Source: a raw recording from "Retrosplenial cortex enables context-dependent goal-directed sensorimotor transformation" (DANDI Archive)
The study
Thirsty head-fixed mice learn to lick for water within 1 s of a 3 ms whisker deflection, rewarded in only one of two background noises alternating every 20 trials; licking after a tone is always rewarded. The authors ask how context changes cortical activity flow from sensation to movement.

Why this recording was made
It is one of many sessions, a calcium-insensitive control for the calcium-imaging mice. Awake mouse PB201 carries GFP (line inferred), so changes reflect blood, movement or stray light, not calcium. The single panel shows left dorsal cortex through the cleared skull: anterior right, lateral up, midline along the bottom; the top right corner is outside the brain. Grey shows dF/F minus each pixel's 25th percentile, from -1.6% (black) to +5.5% (white), without haemodynamic correction. Excerpt 0 to 29.85 s, 200 frames, each averaging 15 raw frames (0.15 s); 27.8 µm pixels, smoothed, enlarged 2x; cells not resolved. Pink noise (whisker rewarded): whisker deflection at 2.9 s (first lick ~3.6 s, water); no-stimulus trial at 15.2 s (no lick response); whisker deflection at 26.5 s (first lick ~27.0 s, water). Other movements are not listed.

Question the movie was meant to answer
What fluorescence changes, if any, occur without a calcium indicator around whisker stimuli, licking and no-stimulus periods, and where?

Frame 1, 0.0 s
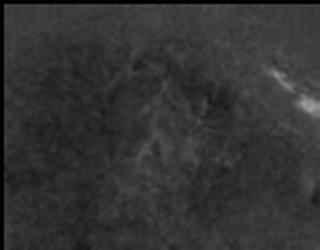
This is the left dorsal cortex of an awake, thirsty mouse whose cells carry GFP, a protein whose fluorescence does not follow calcium. Whisker input normally reaches the barrel cortex, posterolaterally, within tens of milliseconds. It then engages frontal whisker and tongue/jaw motor areas more anteriorly, which help turn sensation into licking. None of that spiking can change GFP brightness directly. What can change it is blood: haemoglobin absorbs both exciting and emitted light, so when active neurons and arousal dilate pial and parenchymal vessels, usually over about a second, the tissue should dim. Brain movement, metabolic autofluorescence and stray light can also contribute. The trials ahead test how much of this could pass for neural activity.

Before the first whisker deflection at 2.9 s, the cortex is near its own low reference level, with only shallow mottling and a slightly dimmer patch in central-anterior cortex. Branching surface vessels stand out faintly brighter through central cortex, so they probably hold slightly less absorbing blood than at reference, or have shifted slightly. The strongest signal is a streak and patch along the anterolateral brain margin. Its sharp, edge-bound shape suggests a marginal vessel, tissue movement or stray light more than cortical activation, but one frame cannot separate these.

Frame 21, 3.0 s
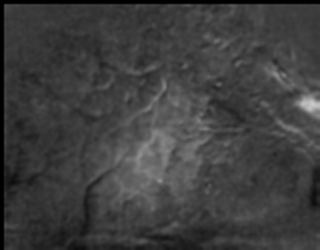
Cortical blood content appears to fall before any whisker input, so this GFP signal is already drifting on its own. After a brief widespread dimming at 0.5 s, central cortex and its branching vessels brighten to about 1.4% at 1.2 s and stay raised through 2.9 s. Calcium cannot drive this; less haemoglobin absorption, perhaps from spontaneous arterial constriction as arousal fluctuates, is the likeliest cause. Medial cortex does the opposite. A branching posteromedial vessel, probably a vein by its course toward the midline, is already dark by 0.3 s and clearest from 1.8 to 2.9 s, together with smaller posterior vessels, so veins probably fill a little meanwhile.

By 3.0 s, about 0.1 s after the deflection and before the first lick, vessel edges sharpen across the cortex. Small vessels show paired light and dark rims, the dark vein narrows to a crisp line without darkening further, and bands appear along the midline. Weaker rims were present from 1.5 s, but this relief fits brain displacement better than dilation, probably from a body or face movement, whether or not the whisker triggered it. No separate barrel cortex response stands out. The anterolateral margin signal nearly vanishes at 1.1 s and then returns, favouring movement or stray light there.

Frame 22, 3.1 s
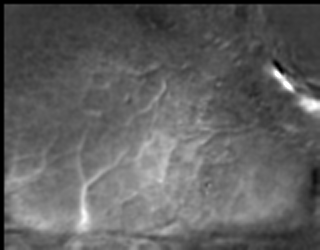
The medial cortex and its surface veins probably lose blood, or are pressed against the skull, about 0.25 s after the whisker deflection and before the first lick at about 3.6 s. The posteromedial vein, dark for the past few seconds, turns bright in one 0.15 s step, most strongly at its midline end. A smaller posterior tree flips too, and tissue along the midline brightens by about 2%, from posterior to frontal cortex.

Branches running in different directions brighten together across their width, so a sideways shift alone fits poorly. Veins that had slowly filled would have blood to lose, and a body movement that changes venous pressure or brain height could empty them at this speed. Stimulus-evoked dilation is too slow and should dim tissue.

At the anterolateral margin, a sharp light-dark pair signals displacement. Barrel cortex brightens only as much as the hemisphere as a whole, so it shows no distinct response, yet the medial frontal brightening could mimic activity.

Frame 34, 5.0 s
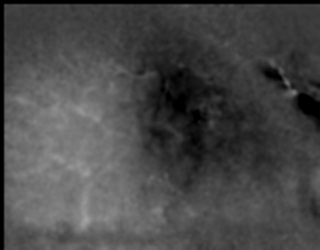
The brain appears to stay displaced while the mouse begins licking, then settles back, uncovering a slower blood signal. Paired light and dark vessel rims are already strong at 3.5 s, just before the first lick, peak around 3.8 to 4.1 s and last through 4.7 s, then largely vanish by 5.0 s. Such simultaneous reversal favours displacement, perhaps with vein compression, over blood loss alone. Jaw, tongue or postural movement is the probable cause; in other mice licking and chewing are among the strongest movers of the brain (PMC12119086). Medial frontal cortex stays bright through this relief and fades with it, so in a calcium movie it could pass for lick-related activity. Barrel cortex meanwhile drops below its surroundings and then rises to about 2% at 4.4 s, which in such a movie could pass for a late whisker response.

A separate dimming has begun by 4.7 s, and by 5.0 s it forms a broad, diffuse dark patch centred near tongue and jaw sensory cortex. That delay, about 2 s after the whisker and 1.4 s after the first lick, fits vessel dilation there, although arousal could contribute. Posterior cortex stays brighter, probably with less blood, so the dimming is regional, not global.

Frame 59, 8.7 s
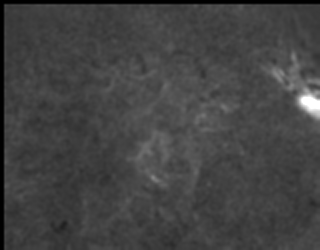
Blood volume in central cortex appears to surge and then clear, the slow haemodynamic course that GFP can report without calcium. The dimming seen at 5.0 s reaches the bottom of the display range by about 5.4 s and spreads posteromedially until 6.2 s, about 3.3 s after the whisker deflection, so its true depth is hidden. Recovery starts laterally and anteriorly by about 6.6 s. Posterolateral cortex, including barrel cortex, stayed outside the dark patch and now overshoots to 1.5 to 1.9% at 6.8 to 7.1 s, probably a passing local loss of blood. A patch in more posteromedial cortex stays dark through 7.7 s and is nearly gone by 8.4 s. It may reflect dilation in trunk or limb cortex during movement, or slower local drainage.

Venous compression probably recurs briefly at 5.3 to 5.4 s, when the posteromedial vein and medial cortex brighten again. From 5.7 to 6.6 s vessel relief returns with its light and dark sides swapped, so the brain has probably moved past its resting position in the opposite direction. The vein fades slowly until 8.1 s, outlasting this relief, so reduced venous blood may contribute as well as displacement. The anterolateral margin turns intensely bright by 8.4 s while cortex stays quiet, which argues against neural or cortex-wide vascular origin there.

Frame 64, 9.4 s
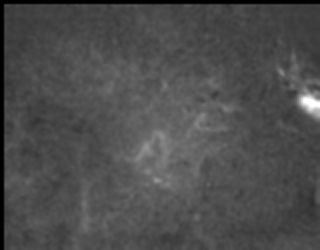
Blood content probably dips slightly below its resting level now that the post-lick surge has cleared. Central, posterior and medial cortex brighten together by about 0.6 to 0.9% between 8.7 and 9.0 s, then partly fade by 9.4 s, while the far anterior and lateral edges change less and the area outside the brain not at all. That pattern argues against a light fluctuation. Central cortex and its looping surface vessels remain the brightest. No listed task event falls here, so this may be vascular rebound, or spontaneous constriction like the rise before the whisker stimulus. A rise within about 0.3 s is quick for vessels, however, so slight movement may contribute. In a calcium movie, such a swell could pass for spontaneous activity.

Small light-dark rims sharpen around anterior-central vessels by 9.3 s, and a vessel near the posterior midline, probably the earlier vein, stands out again, which suggests slight displacement. The anterolateral margin stays saturated while cortex rises and falls, further separating it from cortical blood changes.

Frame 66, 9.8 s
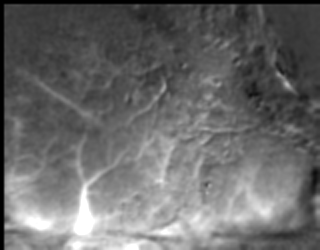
The medial cortex and its draining veins probably lose blood as the brain is pressed toward the skull, with no listed task event to trigger it. The branching posteromedial vessel, barely visible at 9.4 s, brightens along both branches by 9.6 s and saturates at its midline end by 9.8 s, while smaller posterior vessels and medial tissue from posterior to frontal cortex rise too. The vein brightens across its full width without paired rims, which favours venous emptying over sideways shift. In other mouse work, abdominal contraction before locomotion moves the brain; a postural movement could do that here, but none is recorded.

Anterior and anterolateral cortex shows light-dark relief instead, so displacement occurs as well. The bright anterolateral patch disappears by 9.8 s, fitting movement or stray light.

This repeats the 3.1 s pattern without a whisker stimulus, so that earlier response need not have been sensory. In a calcium movie, the medial frontal rise could pass for spontaneous motor activity.

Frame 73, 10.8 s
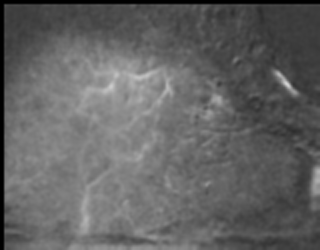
The brain appears to be held displaced for about half a second, then settle back, letting blood return to medial cortex. Vessel relief, medial frontal brightening and the saturated stem of the posteromedial vein persist through 10.2 s, weaken together by 10.5 s, and by 10.7 s the relief is gone and the frontal signal has halved. Such fast, shared reversal favours mechanical compression and release over a change in vascular tone; the vein stays modestly bright, so it may still be refilling.

Posterolateral cortex, including barrel cortex, follows its own course: it sinks almost to reference level at 10.0 s while medial cortex is brightest, then climbs to 2.4 to 2.8% at 10.7 to 10.8 s as medial cortex fades. Lateral surface vessels there brighten along their length with little relief, so lower blood content, perhaps from arterial constriction, is likely. With no whisker stimulus near, this could pass for spontaneous sensory activity in a calcium movie. Faint anterior rims at 10.8 s, with light and dark sides opposite to those at 10.2 s, suggest slight renewed movement the other way.

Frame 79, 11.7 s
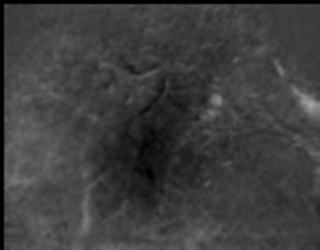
Blood is probably refilling central cortex as its supplying vessels dilate, reversing the low-blood state of 10.8 s. A second brief displacement comes first: vessel relief, midline bands and the posteromedial vein sharpen at 10.9 to 11.1 s and largely fade by 11.4 s, confirming the renewed movement I suspected. The light and dark sides of the rims are swapped relative to 9.8 to 10.4 s, so the brain has probably overshot its resting position, as it did at 5.7 to 6.6 s.

Dimming emerges in central cortex by about 11.1 to 11.3 s and deepens steadily to 11.7 s, spreading medially and posteriorly while posterior cortex stays brighter. A looping lateral surface vessel, bright at 10.8 s, now carries a dark edge along part of its course that outlasts the relief elsewhere, as a widening pial artery would. The posteromedial vein is still faintly bright, consistent with drainage lagging supply.

The dimming starts roughly 1.5 s after the 9.6 to 9.8 s displacement, much like the delay after the first whisker trial, but it is centred more posteromedially and tongue and jaw cortex dims less. With no listed stimulus or lick here, movement or arousal alone may suffice, so the 5.0 s dimming need not be specifically sensory or lick-driven.

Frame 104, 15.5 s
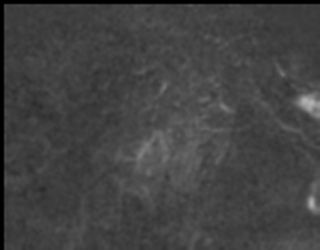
The blood surge in central cortex ends, and blood content then falls slightly below its resting level, as it did after the post-lick surge. The dimming spreads until about 12.3 s, then mostly clears by 12.9 s, recovering anteriorly and laterally before a faint posteromedial remnant. By 13.5 s central cortex and its looping surface vessels are modestly bright, probably from arterial constriction or rebound. The posteromedial vein fades only gradually and is still faintly bright at 15.3 s, without renewed relief, fitting venous refilling over about 5 s. This surge is shallower and shorter than the one after licking, so licking or larger movements may have added to that one.

Posterolateral cortex, probably overlapping barrel cortex, is dimmest at about 14.8 s, before the no-stimulus trial, and recovers by 15.5 s. This is probably a local, spontaneous blood increase. At 15.5 s, 0.3 s into that trial, the brain shows no strong relief or medial frontal rise; the looping vessels were already bright, so their signal is not trial-evoked.

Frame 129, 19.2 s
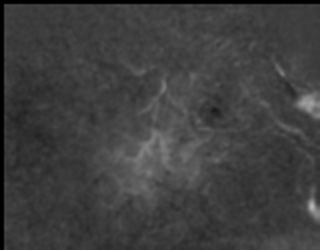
Central cortex slowly loses blood as its surface vessels probably constrict, extending the low-blood state that began before the no-stimulus trial. Diffuse brightening builds until about 18.0 s and largely persists at 19.2 s. The looping vessels brighten along their length, and fine lateral branches become traceable by 19.2 s. This connected tree, without midline bands, looks like narrowing pial arteries rather than displacement. The posteromedial vein moves the other way: its brightness is gone by about 16 s and by 17.9 s it is dark, so it has probably refilled, as it had before the first whisker trial.

The no-lick trial brings no broad dimming in the 4 s after its onset, only a shallow dip of about 0.6% outside central cortex near 16.2 s. The lick trial and the 9.8 s displacement were both followed by blood surges. This supports movement or associated arousal as their trigger, though there is only one example of each.

A focal patch in anterior-central cortex darkens gradually from 16.1 s, with a core about half a millimetre wide by 19.2 s. The same spot was dim before the first trial and brighter than its surroundings during both surges, so it belongs to this site rather than to one event. Local dilation is possible, but so is a fixed vessel whose contrast opposes the tissue around it. In a calcium movie, these opposite trends could pass for sustained activation beside local suppression.

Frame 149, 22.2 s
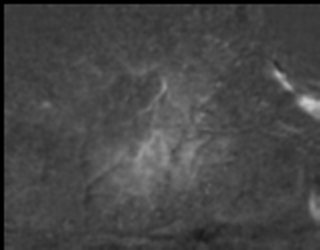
Central cortex stays in its low-blood state, with the looping surface vessels and surrounding tissue bright throughout, so the supplying arteries have probably remained constricted for several seconds. No broad dimming has followed the no-lick trial even 7 s after its onset, which strengthens the link between the earlier surges and movement or arousal. The posteromedial vein stays faintly dark throughout without widespread relief, so it probably remains well filled.

The focal anterior-central dark spot loses its core by about 20 s, leaving a weaker, more diffuse dimness that evens out with its surroundings by about 22 s, as if a local dilation had relaxed.

By 22.2 s the brain is probably displaced again: the vein's dark edges sharpen, midline bands appear, small light-dark rims form anterior to central cortex, and the anterolateral margin streak brightens abruptly. This resembles the 3.0 s pattern but has no listed trigger, so that pattern need not be whisker-evoked. A small postural or face movement is a plausible cause.

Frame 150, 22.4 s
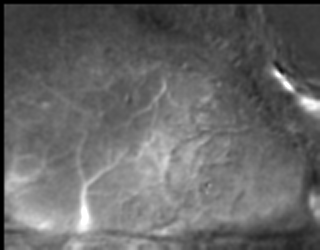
The low-pressure veins of medial cortex probably empty as the brain is pushed against the skull, about 4 s before the next whisker deflection. The posteromedial vein, faintly dark for the past 4 s, turns bright along both branches and saturates at its midline end within about 0.15 s. Smaller posterior vessels and medial tissue as far as frontal cortex brighten with it. The looping central vessels, already bright, gain only about as much as the tissue around them, as stiffer, higher-pressure arteries would.

The vein also went from dark to bright at 3.0 to 3.1 s, after a similar quiet period, so the same movement probably underlies both: veins that filled at rest are suddenly emptied. This second unprompted repeat further weakens a specifically whisker-evoked reading of the first.

Light-dark rims around anterior-central vessels show tissue displacement too, while the far anterolateral cortex darkens, so the brain may tilt rather than simply rise. The medial frontal rise could again pass for motor activity. If movement or arousal drives the blood surges, central cortex should dim within about 2 s.

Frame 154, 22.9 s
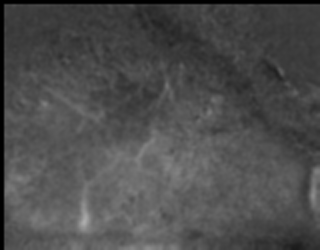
The brain is pressed and shifted for about half a second, then springs back almost at once, letting blood return to medial cortex. The posteromedial vein's stem and the medial frontal rise peak near 22.5 s and ease by 22.8 s, when light-dark rims instead become strongest across lateral and anterior vessels. Compression and sideways shift therefore peak at different times, as if the brain rocked during a probable postural or face movement. The anterolateral margin flips from bright to dark by 22.6 s, supporting displacement there.

By 22.9 s most rims and much of the frontal rise vanish within one 0.15 s step, too fast for vascular tone. The vein stays modestly bright, probably still refilling.

A diffuse dim patch over the expected site of barrel cortex stands out after release. It has been falling relative to the rest of cortex since 22.4 s, as it did during the compressions at 3.3 to 3.9 s and 9.8 to 10.2 s. It may be early dilation, perhaps from whisking during the movement, or cortex that compression simply spares. The predicted central blood surge is not yet established. In a calcium movie, the brief frontal rise could pass for a motor transient and the barrel patch for suppression.

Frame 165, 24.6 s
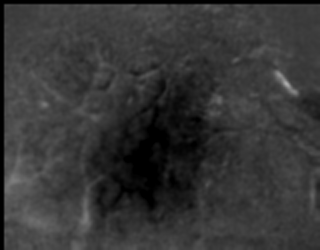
Blood is probably surging into central cortex as its supplying arteries dilate, fulfilling the prediction made at 22.4 s almost 2 s before the next whisker deflection. Dimming emerges by about 23.7 s, roughly 1.3 s after the vein brightened, and deepens quickly. By 24.0 s it follows branching vessels, including part of the lateral loop that was bright at 23.3 s, and by 24.6 s it fills the surrounding tissue and reaches the display floor. Dark branches toward the midline fit dilated arteries feeding a spreading parenchymal blood increase.

Before this, nearly the whole cortex brightens at 23.3 s with the posteromedial vein and almost no relief. Posterolateral cortex reaches about 2% at 23.4 s, reversing the barrel dimness of 22.9 s, so blood probably leaves it briefly. Strong vessel relief follows from 23.4 to 24.2 s with its light and dark sides swapped relative to 22.5 to 22.8 s, so the brain again probably overshoots its resting position. The relief then mostly fades while the dimming grows, so displacement cannot explain the dimming.

The surge begins anterior and medial to the barrel patch of 22.9 s, so that patch was not its onset. A third surge following displacement, the second without a listed stimulus or lick, strengthens the movement or arousal link. The coming whisker trial may inherit this falling baseline.

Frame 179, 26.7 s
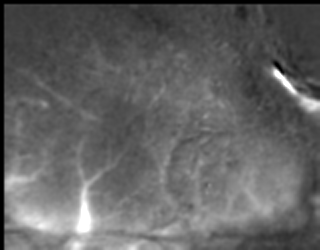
The medial veins probably empty again as the brain is pressed toward the skull, about 0.2 s after the second whisker deflection and before the first lick. Between 26.4 and 26.7 s the posteromedial vein goes from faint to saturated at its midline end, and medial tissue brightens from posterior to frontal cortex. A light-dark pair at the anterolateral margin signals displacement, while barrel cortex shows no distinct response.

Both whisker trials now show this at similar latency, and the no-stimulus trial did not. The deflection may therefore trigger a startle or lick-preparing movement, so I discounted a whisker link too strongly at 22.4 s, although the same pattern also occurs unprompted. It is not specific to whiskers: in another session of this mouse, the rewarded tone was followed by the same medial brightening before the first lick. Nor does it need a lick, since another GFP mouse showed it after an ignored deflection, though a third did not. In other mice, sounds alone evoke small stereotyped body movements, some within 50 ms (PMC9905016). If time-locked, the frontal rise would survive trial averaging and could pass for pre-lick motor activity.

The preceding blood surge holds until 24.9 s, then clears rapidly by 25.4 s, last posteromedially, despite brief displacement at 25.5 to 25.7 s. The trial therefore begins from a largely recovered baseline, not the falling one I expected.

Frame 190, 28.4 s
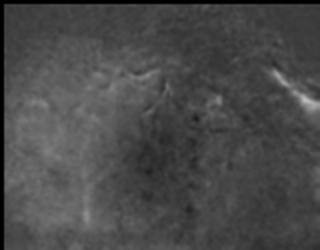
Blood is probably beginning to surge into central cortex again, now after the second whisker trial and its licking. A dark patch starts to form by 28.1 s and is clear at 28.4 s, about 1.9 s after the deflection and 1.4 s after the first lick, while posterior cortex stays brighter. Small dark spots within and anterior to it may be dilating penetrating vessels. The patch persists as vessel relief fades, so displacement alone cannot explain it. Its timing resembles the 5.0 s dimming and the two unprompted surges, again favouring movement or arousal over a specifically sensory cause.

Before this, compression peaks at about 26.9 s, just before the first lick, and is already easing at lick onset: the posteromedial vein saturates and medial frontal cortex reaches about 3%, and both fall away by 27.6 s. Barrel cortex again sinks, to about 0.3% at 27.2 s, then climbs to about 1.6% by 27.8 to 28.1 s, the same dip and rise seen in the earlier sequences. Relief and the vein partly return at 27.8 to 28.1 s, without the frontal rise and with the rims' light and dark sides swapped, so the brain probably overshoots in the opposite direction. In a calcium movie, the first rise could pass for pre-lick motor activity, the barrel rise for late sensory activity, and the dimming for later suppression.

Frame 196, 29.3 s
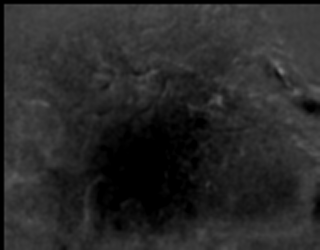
Blood volume in central cortex is probably still surging as arteries dilate, confirming the onset suspected at 28.4 s. Dimming deepens beneath a brief displacement and reaches the display floor at 28.9 s, then spreads medially and anteriorly through 29.3 s, about 2.8 s after the deflection and 2.3 s after the first lick. The first whisker trial produced a similarly late, saturated surge, but it lay more laterally and anteriorly, nearer tongue and jaw cortex; only their overlap in central cortex would survive trial averaging as false late suppression.

The abrupt darkening between 28.7 and 28.9 s spans the whole cortex and is too fast for dilation alone. Veins and medial tissue brighten briefly at 28.7 s with midline bands and relief of the swapped, overshooting kind; as this ends, blood probably returns and the surge is unmasked. The posteromedial vein fades more slowly, staying faintly bright beside the dark tissue, consistent with delayed venous refilling.

Posterior, posterolateral and medial frontal cortex now dim more weakly too, by roughly 0.5 to 1% below reference, suggesting a wider, arousal-related component. The anterolateral margin flips from bright to dark, again favouring movement or stray light there.

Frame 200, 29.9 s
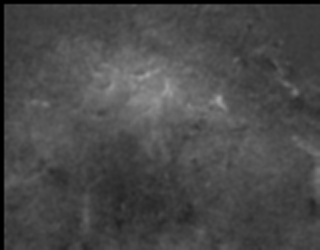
The surge in central cortex is ending, as its supplying arteries probably constrict and blood drains from the tissue. Brightening advances from lateral to medial in every step from 29.3 to 29.9 s, leaving only a grey posteromedial remnant, the same order of clearance as after earlier surges. The looping lateral vessels and surrounding tissue pass straight into the bright, low-blood state by 29.7 s, while medial cortex is still dim. Midline bands and widespread relief are absent, and the posteromedial vein stays faintly bright, so compression explains this poorly, although clearance in about 0.6 s is quick for vessels.

Small dark spots anterior to the patch fade last, as locally dilated penetrating vessels might.

The surge clears by 3.4 s after the deflection, when the first trial's was still at the display floor, so trial averaging would blur the recovery. In a calcium movie, the lateral rise, which includes barrel cortex, could pass for late sensory reactivation.

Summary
Active neurons cannot change GFP brightness through calcium, but haemoglobin absorption and brain movement can. Four sequences dominate this movie, each with a fast and a slow part. The fast part is probably brain displacement with compression of medial veins: the posteromedial vein and medial cortex brighten, often with paired light and dark vessel rims (3.1 to 4.8, 9.6 to 10.5, 22.4 to 22.8 and 26.7 to 27.3 s). About 2.5 s after onset in the first sequence, and 1.1 to 1.4 s in the others, the rims return with their sides swapped, so the brain probably overshoots its resting position. Barrel cortex meanwhile lags, dipping relative to the hemisphere and then brightening to between 1.5 and 2.5% (4.4, 10.7, 23.3 and 27.9 s). The slow part is probably arterial dilation filling central cortex with blood, seen as broad dimming (4.7 to 8.4, 11.1 to 12.9, 23.7 to 25.4 and 28.1 to 29.9 s). It begins roughly 1.3 to 1.6 s after displacement starts and reaches the display floor in all but the second surge. Between surges, central cortex and its looping vessels brighten, most persistently from 13.5 to about 22 s, probably as arteries constrict, while the vein slowly darkens, probably refilling. Two sequences followed whisker deflections and licking; two had no listed trigger. In other head-fixed mice, brief body twitches alone dilate somatosensory arteries and raise blood volume (PMC8802326), so movement or arousal may drive all four, but neither was recorded here.

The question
The movie answers this partly. Sizeable changes occur without a calcium indicator. After both whisker deflections, medial tissue as far as frontal cortex brightens by 2 to 4% before the first lick (3.1, 26.7 s); it rises again during licking in the first trial (3.8 to 4.1 s) but is already easing at lick onset in the second (27.0 s). Central cortex dims later (5.0 to 6.2, 28.4 to 29.3 s), first near tongue and jaw cortex in trial one, more posteromedially in trial two. Barrel cortex shows no distinct early response, only the later dip and rise. The no-stimulus trial brings neither rapid medial brightening nor broad dimming for 7 s (15.5 to 22 s), only fluctuations of about 0.6%, slow central brightening and a focal dark spot. Similar sequences without listed triggers (9.6 to 12.9, 22.4 to 25.4 s) argue against a specifically sensory cause. Other recordings agree: in another session of this mouse the medial rise followed the whisker and both tones but not the no-stimulus trial, and another GFP mouse showed it after a deflection it did not lick to. So the rise can be stimulus-locked without being whisker- or lick-specific. Few trials and display clipping still limit amplitudes and averages.

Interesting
1. The posteromedial vein is dark for seconds at rest, turns bright within about 0.15 s (3.0 to 3.1, 22.2 to 22.4 s), and after the 9.6 s event takes about 6 s to lose that brightness, turning dark by 17.9 s. Slow refilling after sudden emptying against the skull could explain this. Confidence is moderate, because an axial shift could mimic the fast step. Abdominal muscle recordings, video and two-photon tracking of brain height and vein diameter would test it.

2. Surges tend to clear laterally first and posteromedially last (6.6 to 8.4, 12.3 to 12.9, 29.3 to 29.9 s). Medial tissue may drain more slowly, or dilate longer because trunk and limb cortex remain active. The order is fairly clear; the cause is uncertain. Two-wavelength reflectance imaging with arterial and venous diameters, alongside mapped calcium activity, could separate these.

3. A focal anterior-central spot runs opposite to its surroundings: dim at 0 to 2.5 s and 17 to 20 s while central cortex is bright, and relatively bright during the surges. The same spot darkens during a long quiet period in another session of this mouse, so the site is reproducible. It could be one vessel that dilates at rest, or a fixed structure that blood changes reach differently; which is uncertain. Two-photon diameter measurements there would test it.

